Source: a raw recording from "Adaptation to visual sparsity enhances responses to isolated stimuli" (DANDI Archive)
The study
The authors image genetically targeted neurons of the motion-vision pathways in the optic lobe of living, head-fixed Drosophila by two-photon microscopy while the fly views light and dark patterns. They ask how these neurons adapt to stimulus sparsity, that is, whether contrast changes are rare and isolated or dense.

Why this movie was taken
It is one of many recordings across cell types and flies, not chosen for what it shows, and may be uneventful. Tm3 neurons (ON-pathway medulla cells) express GCaMP6f (brighter = more calcium) in a female, 2-7 days old (+;UASGC6f/+;Tm3/+). One plane, 930 nm excitation. Top: fluorescence. Bottom: difference from each pixel's clip median (grey none, white brighter, black dimmer). This is the first minute of 15, 0 to 59.69 s, 195 frames, each averaging 4 raw frames (about 0.31 s), timed at the stated 13 frames/s; the file also carries a conflicting rate of 3. Scale, and which stimuli were given or when, are not recorded. Background was subtracted and the images smoothed; bleaching was not corrected. Alignment jumps were undone in 10 raw frames; remaining whole-image jumps are not neural activity. Paired black and white edges may be tissue motion, speckle is photon noise, and faint stripes are stray stimulus light. The picture may be rotated or mirrored.

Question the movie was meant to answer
Does calcium in Tm3 neurons change during visual stimulation, and if so where, when and in which direction?

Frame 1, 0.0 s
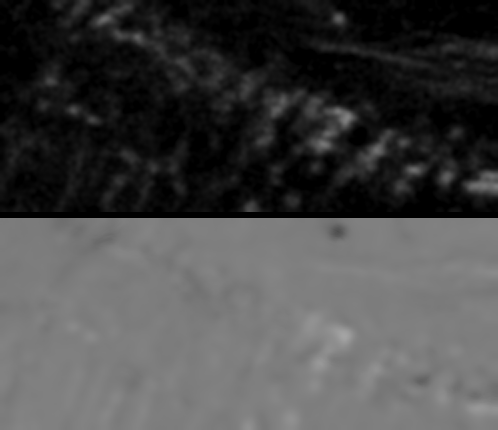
Tm3 neurons carry brightness increments through the fly's ON motion pathway. Each collects input in the outer medulla, largely from L1, then sends an axon through the deep medulla to the lobula, and its cholinergic output there and on T4 dendrites feeds motion detection. In other work, L1 hyperpolarizes to light, and its Tm3 and Mi1 targets respond with the opposite sign; that inversion depends on glutamate-gated chloride channels together with GABA receptors, not on a single synapse (PMC6845231). Tm3 then depolarizes and calcium enters its processes, where GCaMP6f reports it over a few hundred milliseconds. The recording asks whether visual contrast changes this calcium, and where.

At the start, the Tm3 arbors form an oblique band of varicose patches, probably one neuropil layer cut across several columns. Thin parallel processes on one flank and a smooth fibre bundle on the other are likely neurites or axons, though the layers cannot be named without orientation marks. Calcium is uneven. A cluster of arbors in the brighter half of the band sits above its clip median, by about 1.6 times at its upper varicosities, while an isolated spot outside the band, perhaps a bouton or neurite in cross-section, sits below half of its own. Most other processes are near or slightly below median. The raised arbors could be mid-response, spontaneously active, or not yet bleached; one frame cannot decide.

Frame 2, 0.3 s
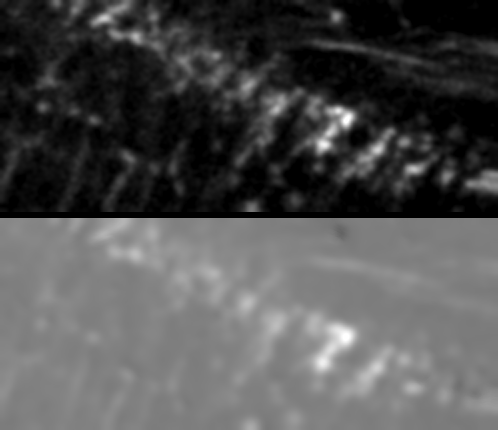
Calcium rises through nearly the whole Tm3 population in view within one 0.3 s interval. Arbors along most of the band brighten about 1.5 to 2.5 times, thin neurites about 1.6 times, and one strand of the fibre bundle more than doubles, so the rise reaches the long processes as well as the arbors. The cluster already above its median stays highest. The extreme-end boutons beside the bundle gain only about a quarter, and the isolated spot stays below its median. Such unequal gains argue against a change in laser power or illumination. The arbors and fibres also keep the pattern they had in the first frame, so a settling focal plane explains little of this.

Near-simultaneous recruitment of columns and fibres suggests a shared input that depolarizes many Tm3 cells and opens voltage-gated calcium channels, as a widespread brightness increment or the start of laser scanning might. That is a guess, since stimulus timing is unknown; a change in the fly's state is another. Bleaching cannot produce an increase, so it does not explain the raised arbors.

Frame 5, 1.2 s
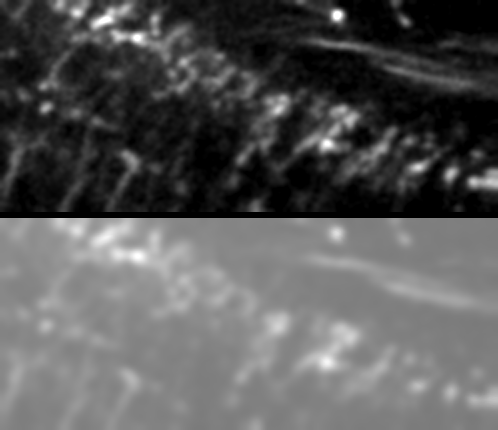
Calcium keeps building across the Tm3 processes while the most active columns already begin to clear it. The brightest arbor cluster peaks at 0.6 s and falls by 0.9 s and slightly further by 1.2 s, still well above its median, and the neighbouring column falls with it. That pace fits calcium being pumped and buffered away after a brief depolarization, blurred by GCaMP6f's own slow unbinding.

Most of the rest still rises or holds. By 1.2 s the two strands of the fibre bundle reach about 3.5 and 2.7 times their medians, from below their medians at the start; thin neurites nearly triple, arbors at the opposite end of the band rise about as much, and the isolated spot moves from below its median to well above. The second fibre strand was already faintly present at the start and brightens in place, and the tissue pattern changes little, so rising calcium in the long processes explains this better than a new depth. Opposite changes in neighbouring parts also exclude one overall gain. A field-wide rise with a faster local response on top would fit shared excitation plus column-specific input, but whether vision supplies either is unproven.

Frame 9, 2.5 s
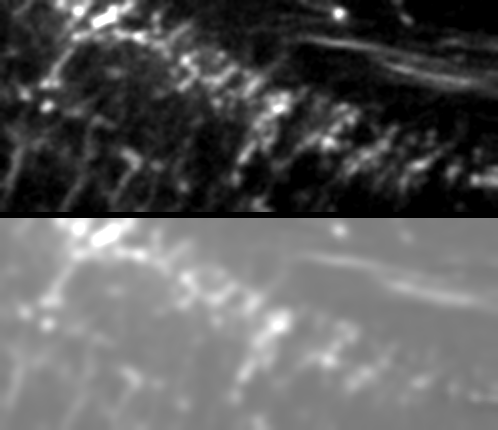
Calcium in the Tm3 arbors is being redistributed along the band while the whole field stays raised. From about 1.8 s, the arbors at the end farthest from the fibre bundle brighten, including a thin branch with its swellings. A mid-band column also climbs, along both its varicosities and the process below them. Its neighbour toward the bundle holds until about 2.2 s and then dims, while arbors farther along that side decline more gradually toward their medians.

The mid-band varicosities keep their arrangement as they brighten, and the fibre bundle barely changes at about three and a half times its median, so a whole-plane focus shift explains this poorly; tilt or local tissue motion could still contribute. The gain spreads across one column-sized territory and the loss across its neighbour. Adjacent columns view neighbouring points in space, so opposite changes would fit a patterned or moving stimulus exciting some Tm3 cells while input to others wanes. Spontaneous activity could do the same, and without stimulus timing a visual cause remains a guess.

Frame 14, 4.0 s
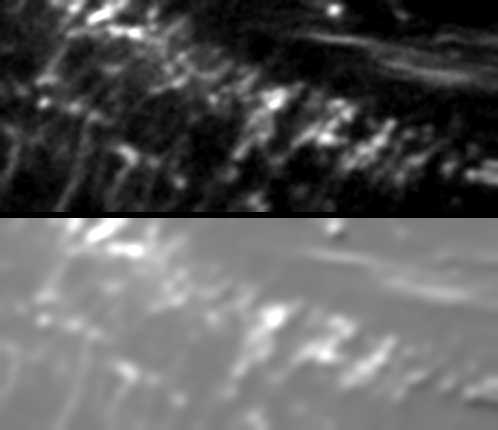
Calcium in two neighbouring Tm3 columns, just bundle-side of the mid-band column, falls and then rebounds sharply. Both fade until about 3.1 to 3.7 s, then brighten together within one 0.3 s step by 4.0 s, about 2.5-fold in the column farther toward the bundle. The mid-band column dips only mildly around 3 s and recovers sooner, while the arbor network on its other side weakens by 3.4 s and recovers only partly.

A slow fall and fast rise suit GCaMP6f: calcium enters quickly through voltage-gated channels during depolarization, then clears by extrusion and buffering. A renewed ON input to those columns is one possible cause; spontaneous activity is another.

The rebound coincides with a sideways displacement of the tissue, seen as paired edges at the isolated spot. With that displacement allowed for, the rise remains and the imaged structures keep their pattern, and the fibre bundle does not brighten. A tilt or uniform gain is therefore unlikely, and local calcium entry is the better reading.

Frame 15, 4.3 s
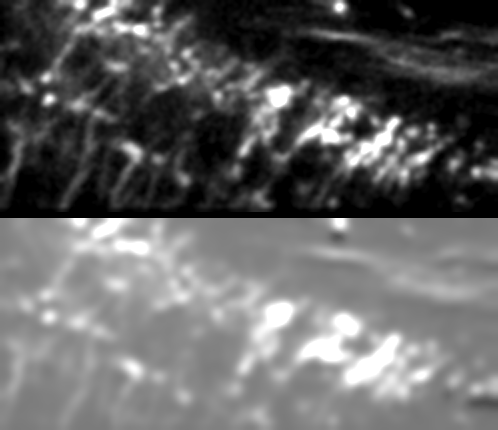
Calcium keeps climbing in the Tm3 columns that rebounded at 4.0 s, and this becomes the strongest surge so far. Over this 0.3 s step both columns brighten strongly along their connected varicosities, reaching five to six times their medians. Arbors farther toward the bundle-side end more than double, from near their medians to clearly above. The mid-band column gains about 40% in its upper swelling and just as much in the dimmer process below it, so the rise appears to run through the connected arbor.

Arbors at the opposite end of the band gain only about 5 to 35%, and the fibre bundle's strands at most about a quarter, so the strong gain is regional, set on a general elevation that has lasted since the first second. The tissue shifts slightly, but the surge fills column-sized territories and stops at their edges, as calcium entry would and a focus change would not.

Neighbouring columns rising together would fit a brightness increment in one part of visual space, perhaps a moving edge. Spontaneous shared input remains possible without stimulus timing.

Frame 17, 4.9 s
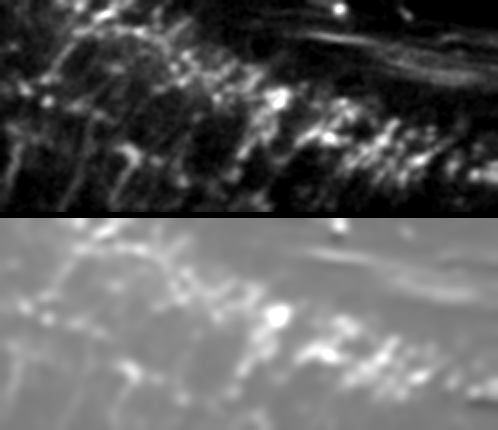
Calcium is now clearing from the two Tm3 columns that rebounded, so their surge ends as a brief transient that peaked near 4.3 s. Both dim sharply by 4.6 s and further by 4.9 s but stay well above their medians. The mid-band column falls less, by about 15% in its upper swelling and in the process below it alike, and its swelling remains the brightest site. Arbors at the opposite end of the band also fade, but the network between them and the mid-band column holds.

The fading varicosities keep their arrangement and the fibre bundle stays steady at about four times its median, so the rise and fall look like real calcium rather than a tilt. Probably depolarization has ended in the most active columns and calcium channels have closed, letting pumps and buffers lower calcium, with GCaMP6f unbinding slowing the visible decay. The bundle's steadiness suggests that calcium clears more slowly from, or is still entering, the long processes. In other work Tm3 responds transiently to brightness increments (PMC12672718), so the arbors' time course fits, but spontaneous activity could look the same.

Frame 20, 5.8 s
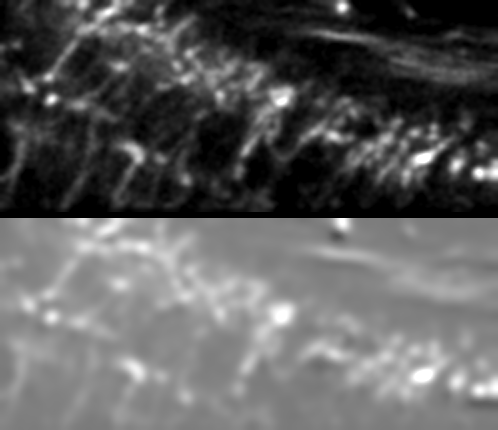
Calcium now rises at the bundle-side end of the band while it keeps clearing from the columns between there and mid-band. After little change to 5.2 s, a spindle-shaped Tm3 varicosity and neighbouring boutons at that end brighten abruptly by 5.5 s and stay high at 5.8 s. The two columns that peaked near 4.3 s hold until about 5.2 s, then fade; the one nearer mid-band dims first. The mid-band upper swelling also declines after 5.2 s.

Calcium entry at newly depolarized sites and extrusion at earlier ones would explain these opposite changes. Because medulla columns map visual space, a later rise farther along the band could reflect a moving or successive ON stimulus, though this is a guess.

However, a branch and spot at the opposite end brighten and sharpen in the same step, so the sequence is not a simple sweep. The slight tissue shift leaves a tilt or focus contribution possible, especially at the two ends.

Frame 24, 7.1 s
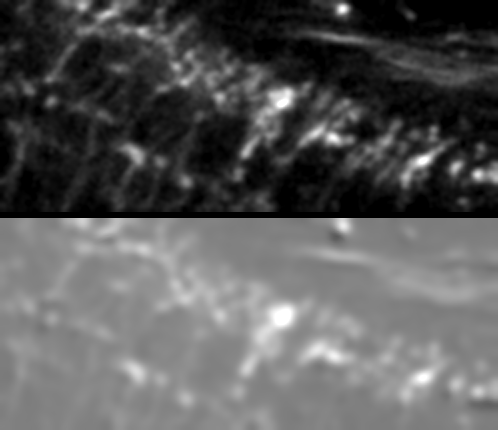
Calcium in the bundle-side Tm3 arbors goes through a second brief cycle, then activity shifts back toward mid-band. The spindle-shaped varicosity dims by 6.2 s, recovers at 6.5 s and peaks at 6.8 s together with the swelling connected below it, then falls by 7.1 s. The column just mid-band of it also dips and rebounds at 6.5 s, but fades sooner. As both decline, the mid-band upper swelling and the adjacent column on its bundle side brighten at 7.1 s.

Repeated entry and clearance, with neighbours peaking at different times, suggests local depolarizations rather than one lasting response. The return to mid-band also weakens my idea of a single ON stimulus moving along the band; successive local contrast changes or spontaneous activity fit better.

Arbors at the opposite end strengthen until about 6.5 s, then fade, while the branch and spot there dim. Thin neurites fade with them by 7.1 s, so a slight tilt may exaggerate this decline.

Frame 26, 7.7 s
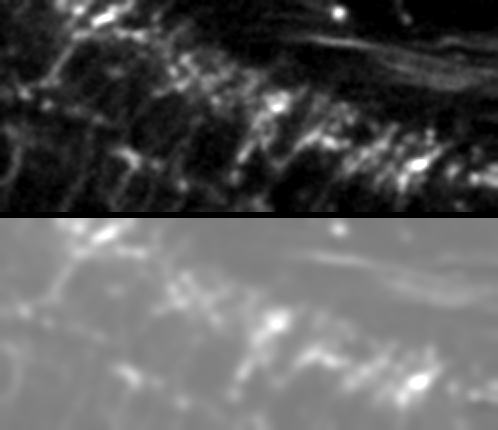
Calcium in the bundle-side Tm3 arbors rises again while mid-band gives up its brief gain. By 7.4 s the spindle-shaped varicosity, the swelling below it and nearby boutons brighten together, and the column just mid-band of them strengthens too. At 7.7 s that column holds while the spindle has eased only slightly. The mid-band upper swelling and its bundle-side neighbour fade over the same steps, as expected if calcium is being cleared there while channels reopen farther along.

The spindle's low point at 7.1 s lasted one frame and coincided with tissue displacement, so the end of that second cycle, as I described it, may partly be motion. Renewed depolarization remains possible.

At the opposite end, the branch brightens abruptly at 7.7 s together with the thin neurite leading from it. The whole tissue shifts in the same step and another thin process sharpens nearby, so a focus change could contribute to this rise, and a visual cause stays unproven.

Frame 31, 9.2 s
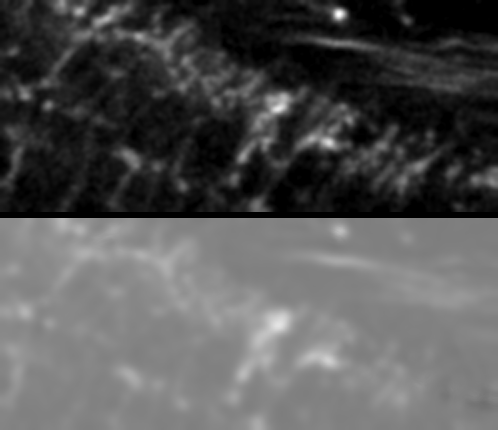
Calcium is clearing from the bundle-side Tm3 arbors, ending their most sustained rise so far. The spindle-shaped varicosity and the swelling below it brighten to a peak near 8.0 s, stay high at 8.3 s, then drop steeply by 8.6 s and approach their medians by 9.2 s. The column just mid-band of them fades too. The spindle's thin outline stays in place and the fibre bundle dims only slightly, so closing calcium channels and continued extrusion explain this better than tissue leaving focus. This staged decay also supports reading the one-frame dip at 7.1 s as partly motion.

The mid-band upper swelling recovers from a mild dip by 8.6 s and stays raised, while its bundle-side neighbour flickers. At the opposite end, the branch fades from 7.7 s as a forked process nearer mid-band brightens until about 8.6 s, then weakens.

Such staggered local transients would fit successive contrast changes at different points in visual space, but spontaneous activity remains possible.

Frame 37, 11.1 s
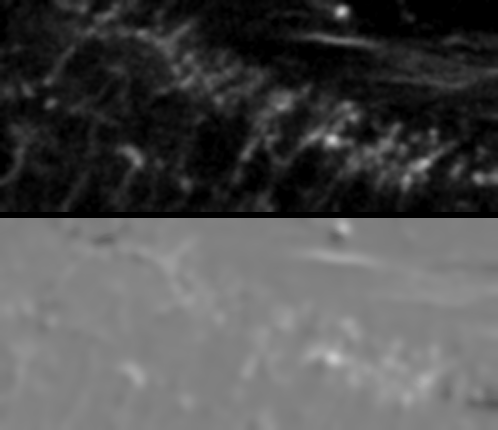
Calcium in the Tm3 columns on the bundle side of mid-band rises again and clears at different rates, and a later transient appears farther along. By 9.5 s, the mid-band column's bundle-side neighbour and the column beyond it brighten together while the mid-band upper swelling dips. The farther column fades by 10.2 s, but the neighbour's bright varicosity stays high until about 10.5 s, perhaps through longer depolarization or slower calcium extrusion. The mid-band swelling recovers at 9.8 s, then declines towards its median by 11.1 s. As it falls, the spindle-shaped varicosity brightens within one step at 10.8 s and has already partly faded at 11.1 s.

That opposite timing favours local calcium entry over a shared gain change. Successive contrast changes at neighbouring points could produce it, as could spontaneous activity.

Beneath these local events the general elevation is running down. Arbors at the opposite end reach their medians by about 11 s and thin neurites fade with them, while the fibre bundle, at nearly three times its median, lags behind. Staggered decline of this kind fits calcium being extruded at different rates in arbors and long processes; a slow drift in depth may add a little.

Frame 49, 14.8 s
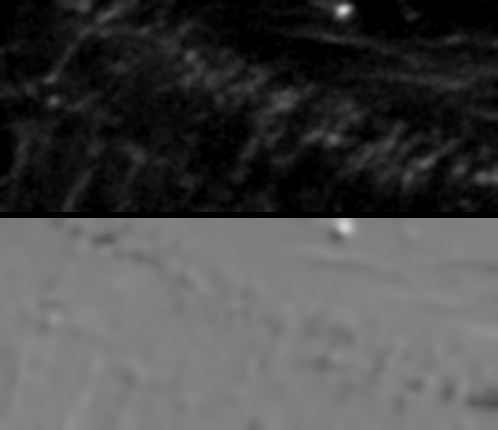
The field-wide calcium elevation ends in this interval, bringing most Tm3 arbors down to or slightly below their medians by 14.8 s. The fibre bundle falls smoothly from almost three times its median to about 1.2 times, arriving last. The spindle-shaped varicosity and the column beside it lose most of their gain by 11.7 s. The bright varicosity nearer mid-band is renewed at 12.0 s, to about twice its median, then drops by 12.9 s. The column beyond it makes only a small, brief recovery at 13.5 s.

Staggered declines suggest depolarization ends at different times, after which calcium extrusion outpaces entry, more slowly in the fibres. Fewer ON inputs, perhaps a sparser stretch of stimulus, could explain the quiet, as could a lull in spontaneous activity or the end of an aroused state.

At the opposite end, the branch and its neurite brighten at 11.7 to 12.3 s, then fade. The tissue keeps the same imaged pattern from about 11 to 14.8 s, so defocus explains little of the late decline. Nor does bleaching, because most arbors and the bundle were about as dim at 0.0 s: the signal has returned to where it began.

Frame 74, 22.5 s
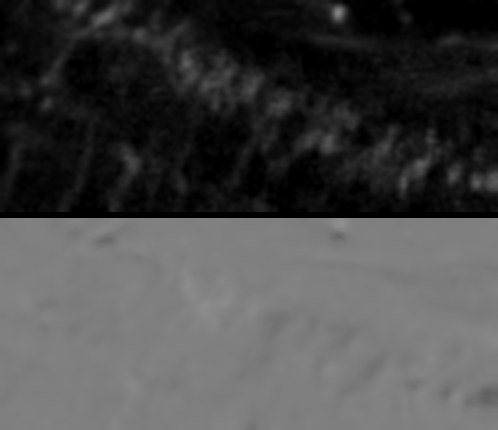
Calcium returns modestly to the Tm3 arbors after the quiet stretch, with different columns leading at different times. A bundle-side column rises first, to about 1.7 times its median at 16.3 to 16.6 s. By 18.5 s the network beyond mid-band, the mid-band column with its lower process, and several bundle-side columns are slightly raised. At 20.0 s boutons at the extreme bundle-side end are brightest while columns nearer mid-band fall below their medians. By 20.6 s the mid-band lower process has its turn, and the bundle-side columns rebound by 21.2 s as the boutons fade.

These opposite changes favour local calcium entry and clearance over a shared gain change. Patchy ON input could drive them, as could spontaneous activity. They stay below twice their medians and leave the fibre bundle near its median, so they are column-sized events without the general elevation of the opening seconds.

At 22.2 and 22.5 s the tissue looks smoothed all over, probably because part of each frame was filled with the clip average after an alignment jump. Calcium cannot be read reliably there, and the faint bundle and blurred varicosities need be neither defocus nor clearance.

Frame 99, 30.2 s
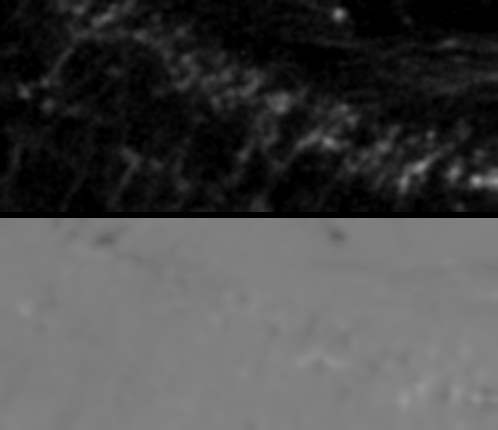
Calcium rises strongly but briefly in the bundle-side Tm3 columns, twice, giving the clearest regional transients since the quiet stretch. These arbors stay near or below their medians through 24.9 s. At 25.5 s the spindle jumps within one step to about twice its median, joined by the neighbour of mid-band, and is back near its median by 26.2 s. By 27.7 s the spindle, the swelling below it and the column beside it brighten together, to between 2.2 and 2.6 times their medians, and by 28.9 s they have lost most of that gain.

The fibre bundle and the rest of the band hardly brighten, and the imaged pattern does not change, so local calcium entry followed by extrusion explains both rises better than focus. An isolated ON input to neighbouring columns could drive them, but so could spontaneous activity.

As these columns fade, the one nearer mid-band peaks in turn at 28.6 s, to about twice its median, and part of it stays mildly raised at 30.2 s. The spindle and swelling have a smaller third rise at 29.8 s. A Y-shaped neurite below the band brightens separately at 23.7 s, but the tissue shifts then, so its rise is less certain.

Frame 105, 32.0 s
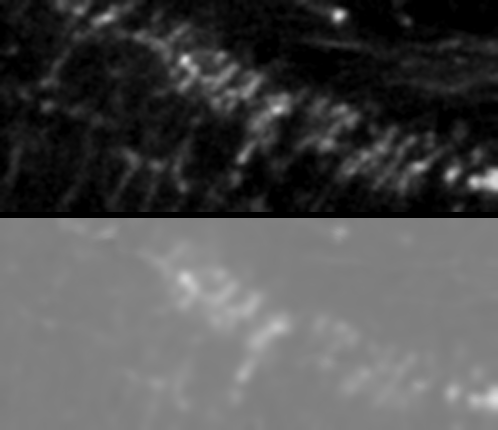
Calcium rises in Tm3 arbors at separated parts of the band, one after the other. After little change to 30.8 s, bundle-side columns gain modestly at 31.1 s while the branch at the opposite end doubles. The extreme-end boutons then brighten abruptly at 31.4 s, to about 2.6 times their median, and fade gradually through 32.0 s. The network beyond mid-band builds from 31.1 s, with a pause, and climbs to more than twice its median by 32.0 s. In that last step the mid-band column joins it, its upper swelling and lower process rising together, as expected if depolarization opens calcium channels along connected arbors.

The columns between these regions gain much less, so this is not a simple sweep along the band. Separate ON inputs, or a broad one reaching columns at different strengths and times, could drive it, as could spontaneous activity.

The fibre bundle barely brightens and thin neurites do not rise in the last step, while the gains at 31.4 and 32.0 s stay inside column-sized territories, which favours calcium. The tissue does drift slowly in depth through this interval, so the branch's rise and the isolated spot's recovery from below its median are less secure.

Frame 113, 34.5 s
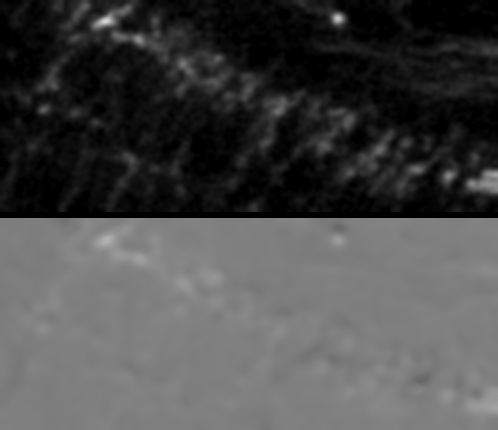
Calcium clears quickly from the Tm3 arbors that surged at 32.0 s, and smaller local rises follow in turn. The network beyond mid-band and the mid-band column lose much of their gain within 0.3 s and approach their medians by 32.9 s, while the extreme bundle-side boutons decline more slowly. The mid-band upper swelling and arbors just bundle-side of it then rise modestly at 33.2 s. By 34.2 s the network is raised again, to about 1.6 times its median, as mid-band fades, and by 34.5 s it has lost about half of that gain.

This second network rise occurs with the isolated spot little changed and the fibre bundle slightly dimmer, so local calcium entry followed by extrusion explains it better than focus. The same holds for the fall after 32.0 s: the spot goes on brightening as the network dims, and the imaged pattern shifts only gradually, so a short depolarization and prompt extrusion suffice. Successive local ON inputs could drive these rises, as could spontaneous activity.

At the opposite end, the branch and forked process brighten at 32.9 and 34.5 s, but the tissue is displaced by 34.5 s, so that later rise is less secure.

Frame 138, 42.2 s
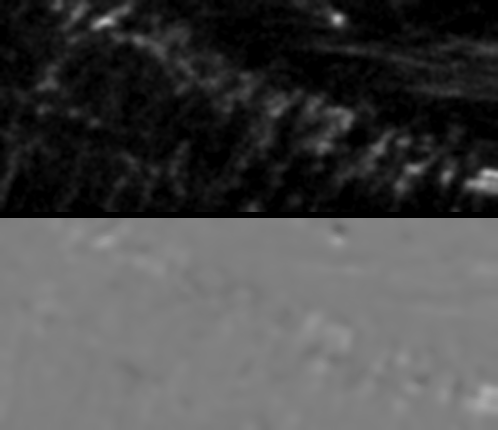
Calcium in the Tm3 arbors changes only weakly here: small local rises, a low across much of the band, then a return first beyond mid-band and afterwards on its bundle side. The bundle-side neighbour of the mid-band column brightens along its lower process at 35.7 s. Near 37.5 to 37.8 s the network beyond mid-band and the extreme-end boutons are raised by about a third in succession. By 39.7 s arbors from the network to the spindle mostly lie at or below their medians. The network recovers to about 1.3 times its median by 40.9 s while mid-band stays low, then fades as the neighbour's upper varicosities and the extreme-end boutons rise by 41.8 to 42.2 s.

A strand of the fibre bundle and the opposite-end branch are slightly brighter at 39.7 s, and the imaged pattern stays the same across the interval, so simple defocus explains that low poorly; reduced depolarization with continued extrusion probably contributes.

The alternation again suggests local inputs, visual or spontaneous. None of the rises exceeds about one and a half times the median, and no stimulus rhythm is evident.

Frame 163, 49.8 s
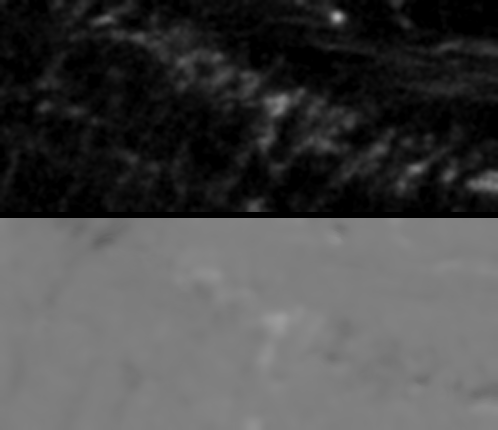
Calcium first peaks and clears in the bundle-side Tm3 arbors, then rises along the fibres and the opposite end, and after a widespread low returns to mid-band. The bundle-side neighbour of mid-band reaches about twice its median at 42.8 s and is back near it by 43.4 s, and the extreme-end boutons follow, falling below their medians by 46.2 s. Meanwhile a strand of the fibre bundle rises smoothly to nearly twice its median at 44.3 s and returns by about 46 s. Thin neurites, the opposite-end branch and the forked process rise with it, while bundle-side columns fall. The depth changes somewhat before this, but does not reverse as the strand fades, so calcium in long processes probably contributes.

One bundle-side column is slightly raised at 46.2 s, but most of the band stays at or below its medians through 48.6 s.

By 49.8 s the mid-band column brightens, more in its upper swelling than its lower process, and the network is slightly raised while the bundle-side end stays low. Thin neurites and the opposite-end branch do not rise in this step, so local calcium entry is likelier than focus.

Patchy ON input after a sparse stretch could produce this sequence, as could spontaneous activity.

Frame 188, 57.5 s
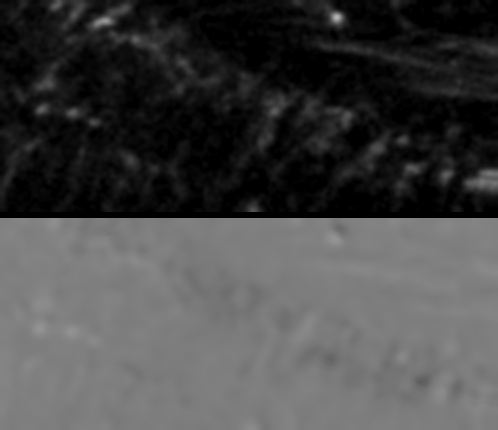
Calcium rises briefly in two adjacent bundle-side Tm3 columns in turn, the best-supported transients of this interval. From 50.5 s the oblique varicosities of the column just mid-band of the spindle brighten, reaching about 2.2 times their median at 50.8 s and staying raised at 51.1 s. Mid-band is back at its median, and the spindle and extreme-end boutons stay low. By 52.3 s the gain is gone, as expected if local depolarization lets calcium in and extrusion then clears it. At 52.6 s the neighbouring column nearer mid-band doubles. Activity then appears farther along, at the opposite end and network by 52.9 s, and by 53.5 s the spindle rises to about 1.5 times its median with modest gains in mid-band and the network.

The opposite-end branch is raised from 54 s, and by 56.3 s the arbors from there to the network are strongly raised, but thin neurites rise with them, so a depth shift may add to this. By 57.5 s most arbors from the network to the bundle side fall below their medians while the imaged pattern moves away, again suggesting a depth shift alongside clearance.

Local calcium changes therefore recur, but without stimulus timing they cannot be assigned to vision rather than spontaneous activity.

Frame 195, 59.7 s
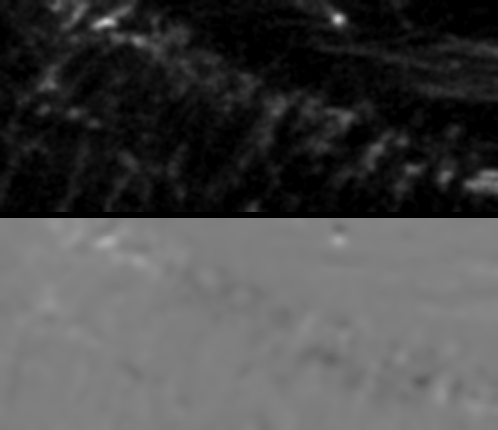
Calcium stays at or below its median in much of the Tm3 band, with the clearest gains at the end opposite the bundle. Mid-band and bundle-side columns recover only slightly at 58.2 s, then fall back by 58.5 s. The opposite-end branch brightens by 58.2 s and eases. By 59.1 s the adjoining process toward the network and a separate row of boutons brighten strongly, the boutons to about 2.4 times their median; the boutons lose most of that gain by 59.7 s as the branch strengthens again.

Calcium entry followed by extrusion could produce this brief rise. Thin neurites below the boutons brighten and fade with them, but the imaged pattern is the same before, during and after, so shared activity in connected processes is likelier than a passing focus shift. The isolated spot's paired edges show displacement at 59.7 s, making the branch's last gain insecure. The low bundle-side arbors may owe part of their dimness to the depth now imaged.

Over this minute, Tm3 calcium first rose and fell across the whole field, within about 14 s, and afterwards rose and cleared locally, often at different times in neighbouring columns. Without stimulus timing, neither a visual response nor adaptation to sparsity can be established.

